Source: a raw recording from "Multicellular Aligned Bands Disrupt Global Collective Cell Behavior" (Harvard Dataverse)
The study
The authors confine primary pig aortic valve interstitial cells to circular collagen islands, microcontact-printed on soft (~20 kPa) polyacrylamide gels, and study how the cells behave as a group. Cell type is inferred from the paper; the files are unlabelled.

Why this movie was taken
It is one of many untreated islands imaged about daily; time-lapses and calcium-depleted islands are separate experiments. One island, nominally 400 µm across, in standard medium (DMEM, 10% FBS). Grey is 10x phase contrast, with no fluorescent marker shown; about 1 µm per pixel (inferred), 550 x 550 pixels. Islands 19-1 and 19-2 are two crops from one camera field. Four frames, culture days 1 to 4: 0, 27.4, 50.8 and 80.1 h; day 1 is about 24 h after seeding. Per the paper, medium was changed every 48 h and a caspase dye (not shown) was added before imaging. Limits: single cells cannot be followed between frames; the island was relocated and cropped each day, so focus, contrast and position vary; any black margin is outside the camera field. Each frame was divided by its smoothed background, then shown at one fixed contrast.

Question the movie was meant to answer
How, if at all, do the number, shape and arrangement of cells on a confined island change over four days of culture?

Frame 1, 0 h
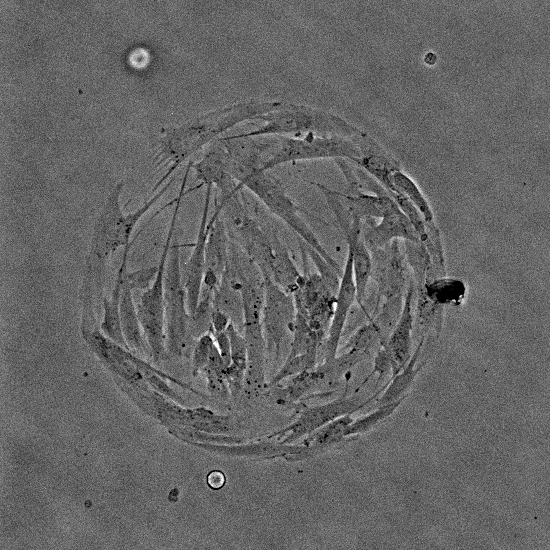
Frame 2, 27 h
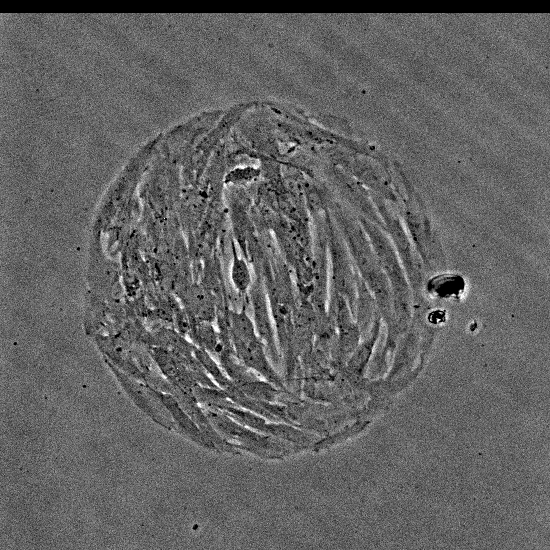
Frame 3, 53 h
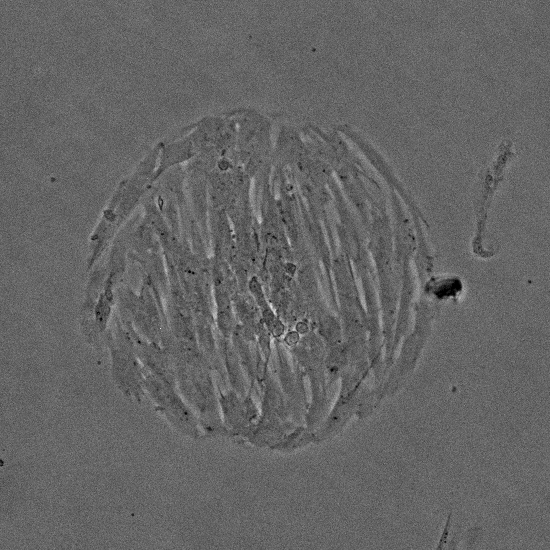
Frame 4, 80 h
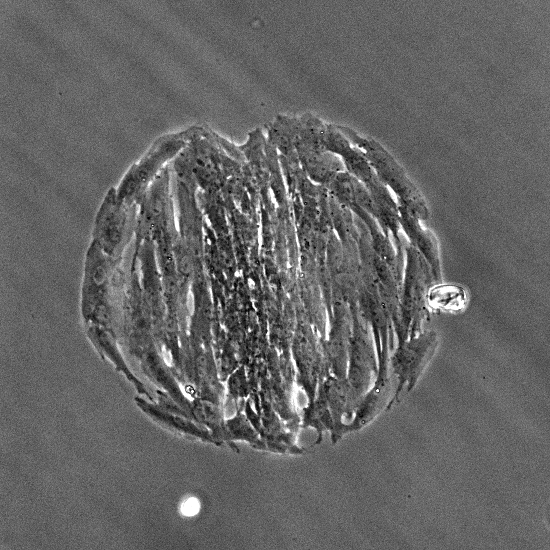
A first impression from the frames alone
The edge notch opens at a pole of the spindle axis, apparently where the early rim of circumferential cells is no longer evident. Seen: at 0 h curved cells trace the top edge in overlapping arcs. By frame 3 long spindles run up to that edge and its outline is faint. By frame 4 a concave notch lies there, while both flanks are still lined by curved cells. Known: stress-carrying spindles load adhesions mostly at their ends, and spindle nematics in discs tend to place defects at the two poles of the axis. Inference: rim-parallel cells may act as a hoop that shields the edge, so alignment could create its own weak points where that hoop is lost. This adds a possible cause to the pole-end pattern already noted. Local death or patchy collagen could do the same.

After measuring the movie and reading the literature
Aligned cell bands may pull off at ends
On 3 of 4 round islands of heart-valve cells the edge was open by day 4 close to an end of the central band of parallel cells, usually where the encircling edge cells had become less orderly by day 3, but no force, adhesion or cell-death signal was available to show the cause.

What cannot be tested comes first: the files hold no traction, adhesion or death signal, and frames are a day apart, so cause and mechanism are inferred. There are only four islands.

The notch is real. On day 4 the main island has a halo-lined concavity about 33 px deep and 32° wide, 3° from a pole of the spindle axis. Rim-parallel order there fell from 0.52 on day 1 to about zero on day 3, while the opposite pole kept 0.28 and the flanks 0.48. The outermost strip still scored 0.30, so the rim layer had thinned rather than demonstrably vanished.

It repeats in part. On day 4 the edge is open near a pole in 3 of 4 islands, at 4 of 8 poles. Island 7-1 shows thin strands over a blunt band end. Island 15-1 opens near both poles, but its lower-left side already looked cut away on day 1, before alignment there, so uneven collagen is plausible. Island 3-1 has an aligned band and no notch; strands inside its rim may mark a band end pulling away, but the frame is out of focus. I infer that band ends detach; this fits the pole positions but does not explain why four poles held.

The reader's extra claim, that missing rim cells permit the opening, is partly supported. On day 3 notched poles had less rim-parallel order than closed ones (0.12 versus 0.35, four against four; one-sided p 0.014-0.071). Without the pole already notched on day 3, p is 0.029-0.143. Steeper spindles do not account for it: steepness inside the rim was the same at notched and closed poles, and the difference survived adjustment. Against it, 15-1 upper right opened with rim order no lower than at closed poles, day-2 order hardly differed (0.44 versus 0.46), a thin rim layer persisted at the 7-1 site, and in 3-1 the weakest rim also lay at a pole but no notch followed. Poles of one island are not independent.

Processing is unlikely to have made the notch, which is halo-lined and clear of the crop margin. Daily snapshots could, however, hide death, handling damage or gaps that opened and closed. A compact dark body on the later notch's radius on day 2 keeps local cell loss alive.

The source paper could not be opened; its title shows that banding is known. The nearest paper opened reports boundary fibroblasts turning radial around whole discs, without pole failure in the passages read. Blinded scoring of the full daily archive is the next test.

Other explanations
1. Geometry (about 45% as the full account of the rim association): spindles meet the rim steeply at poles, so low rim order and band ends coincide. For: rim order falls at most poles, notched or not; in 3-1 the day-3 minimum (0.16 at 195°) is also at a pole, with no notch following. Against: spindle steepness 40-90 px inside the edge did not differ between notched and closed poles (p about 0.5), and rim order adjusted for it was still lower at notched poles (p 0.014-0.029; 0.029-0.057 without 15-1 lower-left). The adjustment is a line through eight points.

2. Local death, rounding or cell loss (15%). For: in main frame 2 a dark compact body with a bright halo lies at about (245,170), on the later notch's radius but about 70 px inside the edge. Against: gone by frame 3, when the edge there is covered. The caspase channel is not supplied.

3. Uneven collagen print (main 10%; 15-1 lower-left about 50%). For: 15-1 lower-left looks cut away on day 1 (27 px, within tracer error but visible by eye). Against: cells cover the later main and 7-1 sites on days 1-3.

4. Medium change or handling peeling cells (10%): could trigger failure; would not by itself choose poles.

5. Display, focus or crop artefact (under 3% for the main notch): halo-lined, away from the crop margin.

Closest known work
PMC8478414 (opened, passages), the nearest: fibroblasts on 344 µm circular patterns. Same: REF 2c boundary cells turn from circumferential at 24 h to radial at 48 h, needing contractility and cell-cell adhesion; 3T3 cells stay circumferential. Differs: radial all round the rim, rigid substrates, no pole notch in the passages read. Left as new: an opening at the pole of a single aligned band, with rim order reduced there beforehand in main and 7-1.

PMC13469578 (opened, passages): model in which pairs of +1/2 nematic defects concentrate strain and open holes; cites experiments on soft substrates. Differs: epithelial motivation, extensile activity, interior holes, no confined rim.

PMC11285874 (opened, passages): cells retract and detach at the edge of adhesive micropatterns on polyacrylamide. Differs: cell aggregates, cyclic, not tied to an alignment axis.

PMC8767198 (not opened; abstract opening only): predicts defect positions of spindle cells in confined shapes. Differs: no rupture in the text seen.

PMC10334361: source paper, could not be opened.

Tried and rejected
A first texture-threshold outline leaked into background and was discarded. The replacement polar tracer finds the main and 15-1 notches but bridges the strand-crossed 7-1 opening, and gives a 27 px dip at 164° in out-of-focus 3-1 frame 4 that was not accepted as a notch by eye; counting it would add an opening 37° from the axis. Notch status is therefore partly unblinded judgement. Edge-debris registration rejected rotation as the cause of the 22° shift between the day-3 dip and day-4 notch. Day-4 rim order is not used as evidence of cause because the notch disturbs it. The right pole of 3-1 was inspected and has no open notch, though several dark and bright bodies lie just inside the rim. Island 19-2 could not be opened.

